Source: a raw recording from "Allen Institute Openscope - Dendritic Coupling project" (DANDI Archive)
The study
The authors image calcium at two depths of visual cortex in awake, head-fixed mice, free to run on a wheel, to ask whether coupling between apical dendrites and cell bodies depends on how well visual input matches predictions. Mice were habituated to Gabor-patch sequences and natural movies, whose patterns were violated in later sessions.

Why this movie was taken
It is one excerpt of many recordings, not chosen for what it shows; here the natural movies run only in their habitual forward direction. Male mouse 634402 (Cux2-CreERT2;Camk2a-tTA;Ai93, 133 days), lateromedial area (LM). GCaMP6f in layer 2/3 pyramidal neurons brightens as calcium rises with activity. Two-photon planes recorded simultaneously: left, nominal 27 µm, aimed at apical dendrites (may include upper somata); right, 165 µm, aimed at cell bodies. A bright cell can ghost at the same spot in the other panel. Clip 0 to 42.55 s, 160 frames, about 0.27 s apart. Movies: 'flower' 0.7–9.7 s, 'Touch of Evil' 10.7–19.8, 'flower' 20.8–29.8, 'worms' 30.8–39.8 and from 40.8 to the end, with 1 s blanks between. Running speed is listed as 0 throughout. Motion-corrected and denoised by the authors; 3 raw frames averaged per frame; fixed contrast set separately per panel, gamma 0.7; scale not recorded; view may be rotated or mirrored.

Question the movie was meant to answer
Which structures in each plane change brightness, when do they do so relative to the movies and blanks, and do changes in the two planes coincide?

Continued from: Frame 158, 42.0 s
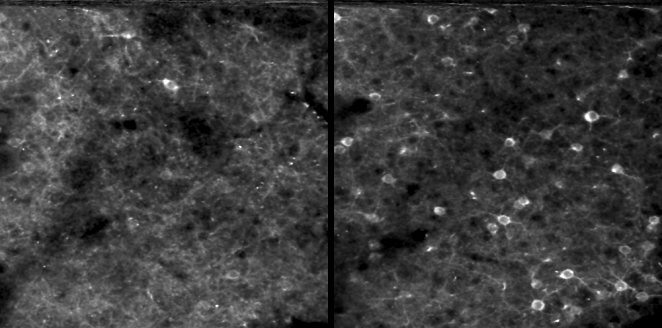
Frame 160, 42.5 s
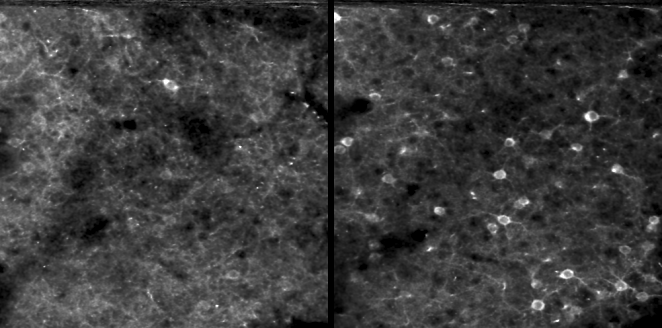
A superficial neurite and a deep neurite end the clip with one more matched event. The short neurite near the lower margin peaks at 42.3 s and is already falling at 42.5 s, so it was not single-frame flicker, and the displaced deep neurite rises and falls over the same frames. This again fits layer 1 branches and a trunk of one cell better than a ghost, which would share a position, although its displacement differs somewhat from that of most earlier pairs.

The superficial neuron with in-plane dendrites ends close to resting brightness about 1.7 s into the second 'worms'. Its soma still stands out at 42.3 s and is fainter by 42.5 s. At the same step, a thin branching process on the far side of its arbor from the steady neighbour becomes distinct, while a few nearby puncta dim. A tuft branch may be taking up calcium, but the steady neighbour's own fine process also sharpens slightly, so a small focal shift could explain part of both changes, and no later frame can settle it.

In the deep plane, one dim edge soma fades and the others hold steady. The clip therefore closes with sparse activity. Position-matched signals across depths are best read as ghosts, whereas displaced, recurring pairs probably link tuft branches to trunks; no tuft–soma pair was demonstrated.

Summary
Layer 2/3 pyramidal neurons combine visual drive near the soma with feedback onto layer 1 tufts, and GCaMP6f reports the resulting calcium. Here somatic bursts were sparse and brief, and most deep somata stayed steady. A diffuse neuropil signal rose and fell by up to a fifth in both planes together, without consistent locking to movies or blanks; arousal, focus or leakage between planes could cause it. A superficial neuron, already active at 0.0 s, fired two bursts at 7.8–9.6 s and one at 37.7–38.8 s. Its branches cleared calcium before its soma, fitting their larger membrane-to-volume ratio. Deep somata burst at 2.4–2.7 s, 3.2–3.5 s, 12.3 s (three neighbours), 13.1–13.6 s and 34.5 s, among others, and several fired more than once. Superficial neurites flared locally, and several did so together with a short deep neurite at a different position, probably branches and trunk of one cell.

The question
Partly. The active structures and their timing are clear: somata and proximal dendrites of a few deep neurons, one superficial neuron, and scattered neurites at both depths. Stimulus locking is not supported. The first 'flower' bursts did not recur in the second, and a forked dendrite that fired within two blanks (rising at 20.3–20.6 and 30.5 s) was silent in two others; still, repeats were few. Changes in the two planes do coincide, in two ways. Superficial spots directly over bursting deep somata (2.4, 3.2, 12.3, 13.1–13.6, 34.5 s) copy them at reduced strength and are best read as ghosts. Displaced pairs are different: a tuft patch and a deep neurite at 2.1 and 18.2 s, another pair at 19.0 and 28.9 s, and single pairings at 22.2, 25.4, 35.1 and 42.3 s. These cannot be ghosts and suggest tuft–trunk coupling. Coupling of a tuft to an identified soma is neither shown nor excluded.

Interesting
1. The tuft patch and its deep neurite rose and fell together in both events here (correlation 0.95), and did so again in a recording of the same field eight days later. Most deep partners lie to the same side, as slanting apical dendrites would. In layer 5 neurons, trunk and tuft are similarly well coupled, while many somatic events fade before reaching the tuft (PMC6974354). One deep neurite likewise flared weakly at 8.6 s without its superficial partner. A shared cell is likely, not proven; shared input remains possible. A z-stack tracing trunk to tuft would test it.

2. The superficial neuron's soma lies in the plane aimed at tufts, with dendrites spreading sideways. It may be an uppermost layer 2 cell; in mouse temporal cortex such cells have oblique or no obvious apical dendrites (PMC5742574), so its coupling rules could differ. Its in-plane soma is secure, its type uncertain. Reconstruction would test this.

3. The forked dendrite's two bursts began 0.4–0.8 s after a film ended and before the next began, but two other film endings drew none. This could be input at the end of a film, internal state, or chance; confidence in any link is low. Many repeats with pupil tracking would help.

